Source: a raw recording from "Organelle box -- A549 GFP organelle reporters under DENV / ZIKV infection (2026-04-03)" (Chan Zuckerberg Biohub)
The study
Live A549 human lung adenocarcinoma cells, each well carrying one GFP-tagged organelle marker, were imaged in 3D every 6 h on a spinning-disk confocal in two uninfected wells, one Dengue-virus well and one Zika-virus well.

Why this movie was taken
It is one of 9 fields from the Zika well D3 with the PNPLA2 marker; other fields show Dengue (C3) and uninfected controls (A3, B3). The collection allows organelles to be compared across conditions; this field was not chosen for what it shows. Left panel: GFP-tagged PNPLA2, a marker for lipid droplets, as a maximum projection that may not span the cells' whole depth, gamma 0.7, fixed contrast; the brightest parts can saturate. Right panel: label-free phase of the same field, one plane. 0.352 µm per pixel. Four frames, at 0, 6, 12 and 18 h after the first; filming began a few hours after virus was added, exact delay and dose not given. No channel reports which cells are infected. Cells can move, divide or detach unseen between frames; bleaching, drift and focus are uncorrected.

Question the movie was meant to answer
Do the PNPLA2-GFP signal and the cells' number, shape and phase texture change over 18 h in the Zika-exposed well, and if so, how?

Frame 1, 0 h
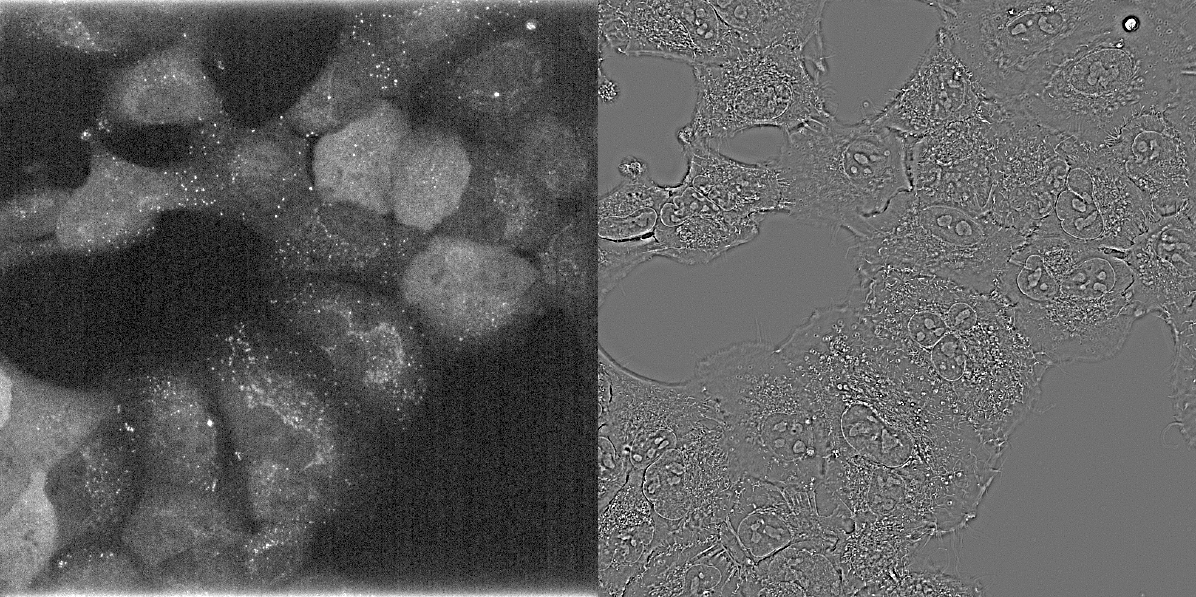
These A549 lung epithelial cells store neutral lipid in droplets, which form from the ER with a triglyceride core under a phospholipid monolayer. PNPLA2 (ATGL) is the lipase that begins triglyceride breakdown, moving between a soluble or ER-associated pool and the droplet surface, where ABHD5 activates it. Its GFP therefore reports where the lipase sits as well as where droplets are; it does not measure lipid content or activity. Zika remodels ER membranes to replicate, and in other studies flavivirus capsid binds droplets and infection alters their turnover, with the direction depending on cell type. The experiment asks whether the lipase's distribution and the cells' health shift as infection could progress.

At this first time point the cells look healthy: they lie flat in connected islands with thin spread margins, intact nuclei with clear nucleoli and granular cytoplasm, and only a few small rounded bodies. One cell appears to hold three clustered nuclei. PNPLA2 varies widely between cells. Some carry a strong, diffuse pool with few puncta, probably reflecting high expression; others concentrate it in small cytoplasmic puncta, likely droplets, or in a mottled band beside the nucleus. Because this heterogeneity is present at the start, and infected cells are unmarked, it cannot be attributed to Zika.

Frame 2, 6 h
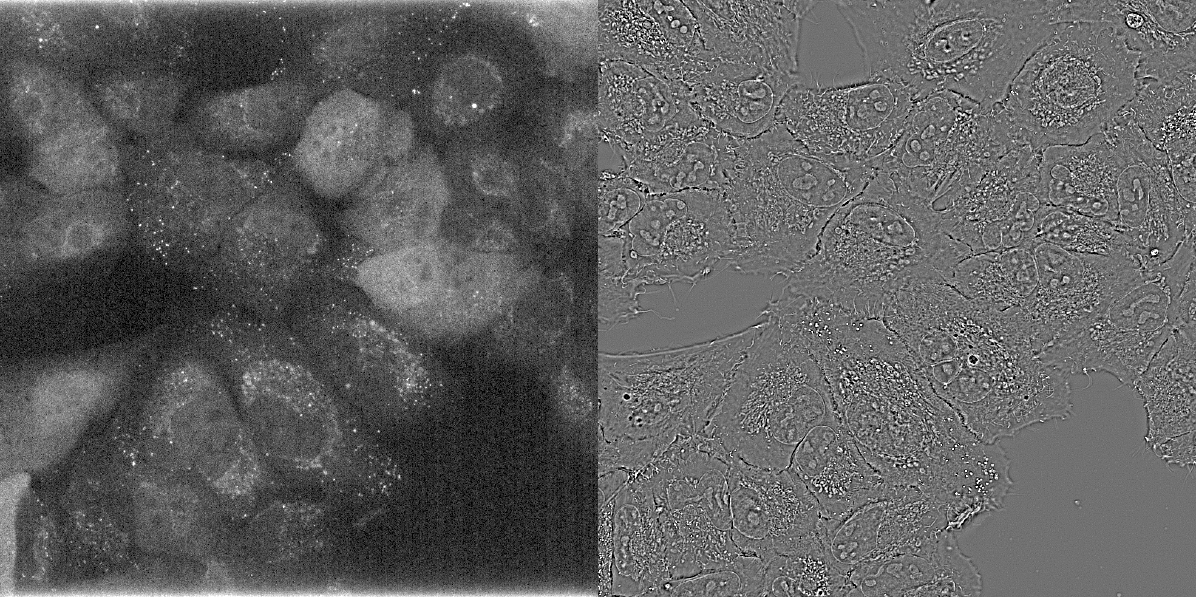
The epithelium is expanding and closing its gaps, behaving like a healthy, motile A549 culture rather than one being killed. Cells now fill the upper-left opening, the left gap has lost more than two thirds of its area and the gap above the middle more than half; the lower-right space is still the largest but has shrunk by about a quarter as cells advance on it. Spreading, migration from outside the field and division could all contribute; six-hour sampling cannot separate them. Nuclei and nucleoli remain distinct, and there is no wave of rounding or detachment. The probable multinucleate cell now has a small round body over its nuclear region, possibly a vacuole or debris.

PNPLA2 remains heterogeneous: bright diffuse cells persist beside punctate ones. In a cell at the lower-right margin the puncta fall among distinct refractile granules, as lipase on lipid droplets would. In a lower-central cell, puncta now ring the nucleus more clearly. Elsewhere faint PNPLA2 rims differ in place: one upper-right cell has a rim around its nucleus and surrounding granules, while a left-hand cell's ring lies over a granular patch beside the nucleus, not around it. The lipase is probably on droplets or ER crowded into the cell centre. Zika replicates on perinuclear ER, but movement, flattening or focus could equally produce these patterns, and uninfected fields also show PNPLA2 concentrated in granular cytoplasm next to the nucleus, so it is not evidence of infection.

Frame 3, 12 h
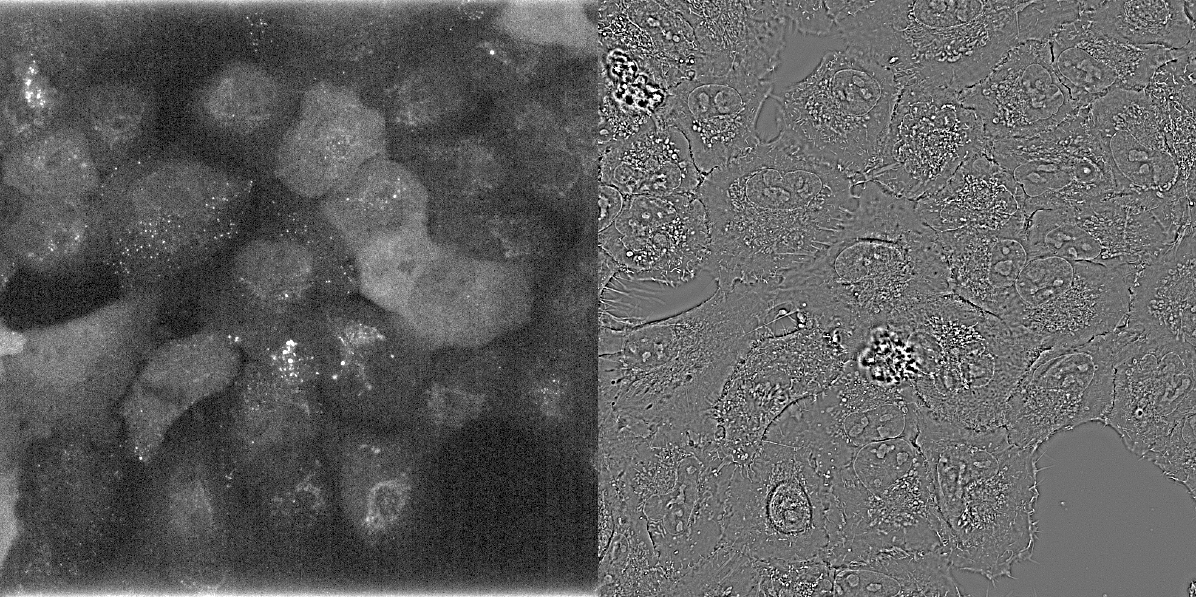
Two cells have probably died while the surrounding epithelium keeps growing together. One coarse, blebbed cluster has appeared among the upper-left cells and another near the centre; both look like apoptotic bodies. The probable multinucleate cell still seems to be alive beside the central corpse, keeping its granular cytoplasm and its own patch of PNPLA2. Most neighbours remain flat with intact nuclei, and cells have advanced into the lower-right space. At the left gap the lower cell has moved forward, while the upper one has drawn back its edge and left fine retraction fibres. Occasional death also occurs in uninfected, crowded cultures, so two corpses do not establish a Zika effect. Debris that settled from elsewhere is another possibility.

Each cluster carries the field's brightest PNPLA2 puncta. Droplets and lipase may be packed together as a dying cell shrinks; dying cells can also accumulate droplets, and autofluorescence could contribute. The strongly punctate lower-central cells seen at 6 h are no longer recognisable; one of them could be the central corpse, but movement or focus could also explain this.

In living cells, puncta are sparser overall: there are about a third fewer for the same cell area than at 6 h, partly because those punctate cells have gone. Uninfected fields also lose puncta during filming, so this need not be viral. One cell left of centre keeps abundant scattered puncta, and diffuse cells persist. A lower cell has a PNPLA2 ring, which lies over granular cytoplasm beside its nucleus and so probably marks gathered droplets or membranes there.

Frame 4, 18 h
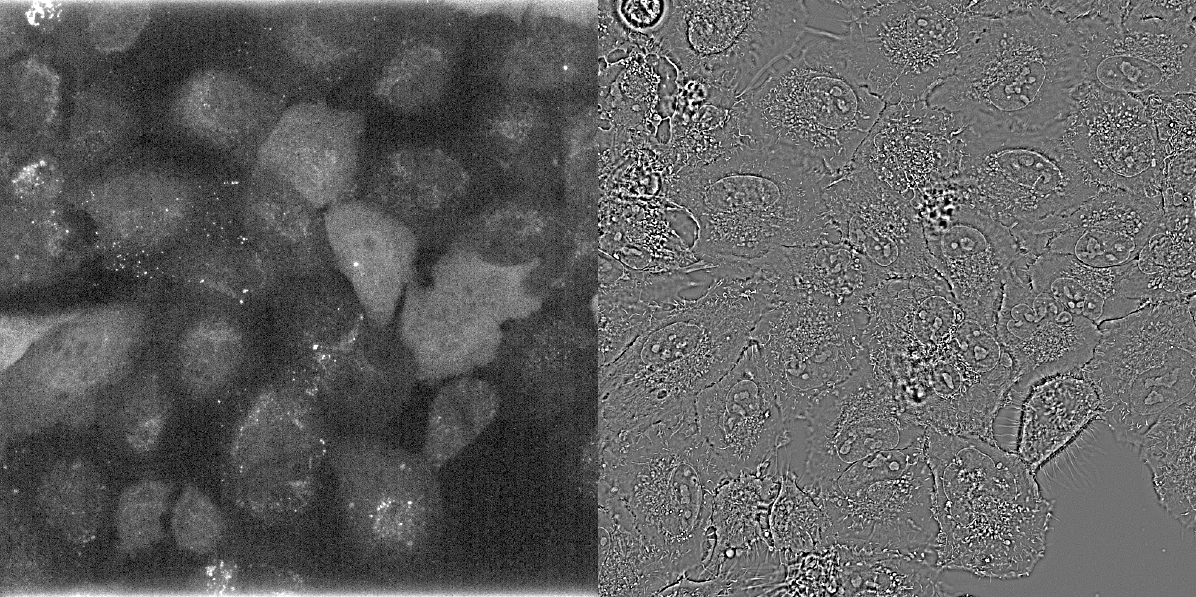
Local death and contraction have increased, although most of the epithelium is still intact and motile. At upper left, cells have contracted and opened small spaces between them, among coarse debris and a rounded body at the field edge, so stress or death is most concentrated there. Elsewhere cells have nearly closed the left gap and edged further into the lower-right space. There, one border cell has contracted and left fine retraction fibres; it could be retracting its margin, rounding before division or becoming stressed, and similar cells occur in uninfected fields. Two small, adjacent cells at lower left with similar PNPLA2 levels may be recent daughters, because a single cell with a similar diffuse signal lay near there at 12 h.

The central cluster is flatter and looser, and now overlies a cell with three intact nuclei, probably the multinucleate cell. PNPLA2 puncta there are dimmer and more dispersed, though some may belong to that living cell. This fits a corpse breaking up on, or being engulfed by, its neighbour, though engulfment is not resolved. The rounded body and coarse clusters at the upper-left and bottom edges have very bright PNPLA2 puncta, but a cluster right of centre and another at upper left have none obvious. Such debris is therefore not always PNPLA2-rich, unless some lies outside the projected depth.

In living cells, PNPLA2 changes little. The left-of-centre cell keeps most of its puncta, and the lower cell's ring has probably become a more compact cluster over the same granular region. Diffuse cells persist, so over 18 h this field gives no uniform response attributable to Zika.

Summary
A549 cells store neutral lipid in droplets, and PNPLA2 begins its breakdown at their surface. The lipase exchanges between diffuse or ER-associated pools and droplets, so its GFP reports location rather than activity or lipid content. Many of its puncta lie on refractile granules, as expected of droplets. At 0 h the cells lay flat in islands, some with strong diffuse PNPLA2 and others with puncta. By 6 h they had closed much of the open space through spreading, migration or division, and puncta lay around the nucleus in one lower-central cell. At 12 h two coarse, PNPLA2-rich clusters appeared, probably dead cells, while the epithelium kept closing. By 18 h the left gap had nearly closed, and the central cluster had loosened over a cell with three intact nuclei. Upper-left cells had contracted among debris and a rounded body, and one border cell had contracted onto retraction fibres. Most cells still had intact nuclei, and diffuse PNPLA2 cells persisted throughout.

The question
This movie answers the question partly. Cells covered about 78% of the field at 0 h and 96% at 18 h; nuclei rose only modestly, from roughly 30 to 35 counted by eye, so spreading probably did much of the closing. Most cells stayed flat and granular. Phase texture coarsened, but it did in uninfected fields too. PNPLA2 puncta per cell area fell by about half, mostly by 12 h; three uninfected fields fell by roughly 30 to 50%, so this is not specific to Zika and could reflect culture time, bleaching or focus. Local death increased, from small round bodies at 0 h to two coarse clusters at 12 h and several at 18 h. Two other fields of this Zika well also had coarse or rounded bodies at 18 h, whereas the three uninfected fields had no comparable new large clusters. That hints at more death in this well, but fields of one well are not independent replicates and no channel marks infection. In another A549 study, normal cells given a low Zika dose kept their confluency for six days (PMC7349056); the dose here is unknown. The movie cannot attribute any change to Zika.

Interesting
Some dying or dead bodies have very bright PNPLA2 puncta (12 h; upper-left and bottom edges, 18 h), but others have none obvious. This could reflect different expression before death, droplet accumulation in some dying cells, or debris lying outside the projected depth. I am fairly sure of the difference, not its cause. Neutral-lipid dye, a caspase reporter, an untagged control and full-depth stacks would test it.

Diffuse and punctate cells coexist at every time point, and in uninfected fields too. High expression may exceed droplet binding sites, or diffuse cells may have few droplets; moderately likely. Lipid staining with oleate loading, alongside expression measurements, would separate these.

A lower cell has a PNPLA2 ring at 12 h and, if it is the same cell, a compact cluster at 18 h, both over granular cytoplasm beside or overlapping the nucleus; a left-hand cell had a similar ring at 6 h. It could mark gathered droplets, ER or a viral compartment; uninfected cells also gather PNPLA2 beside the nucleus, so a viral cause has low confidence. Minute-scale imaging with ER and nuclear markers, then dsRNA or NS3 staining, would test this.

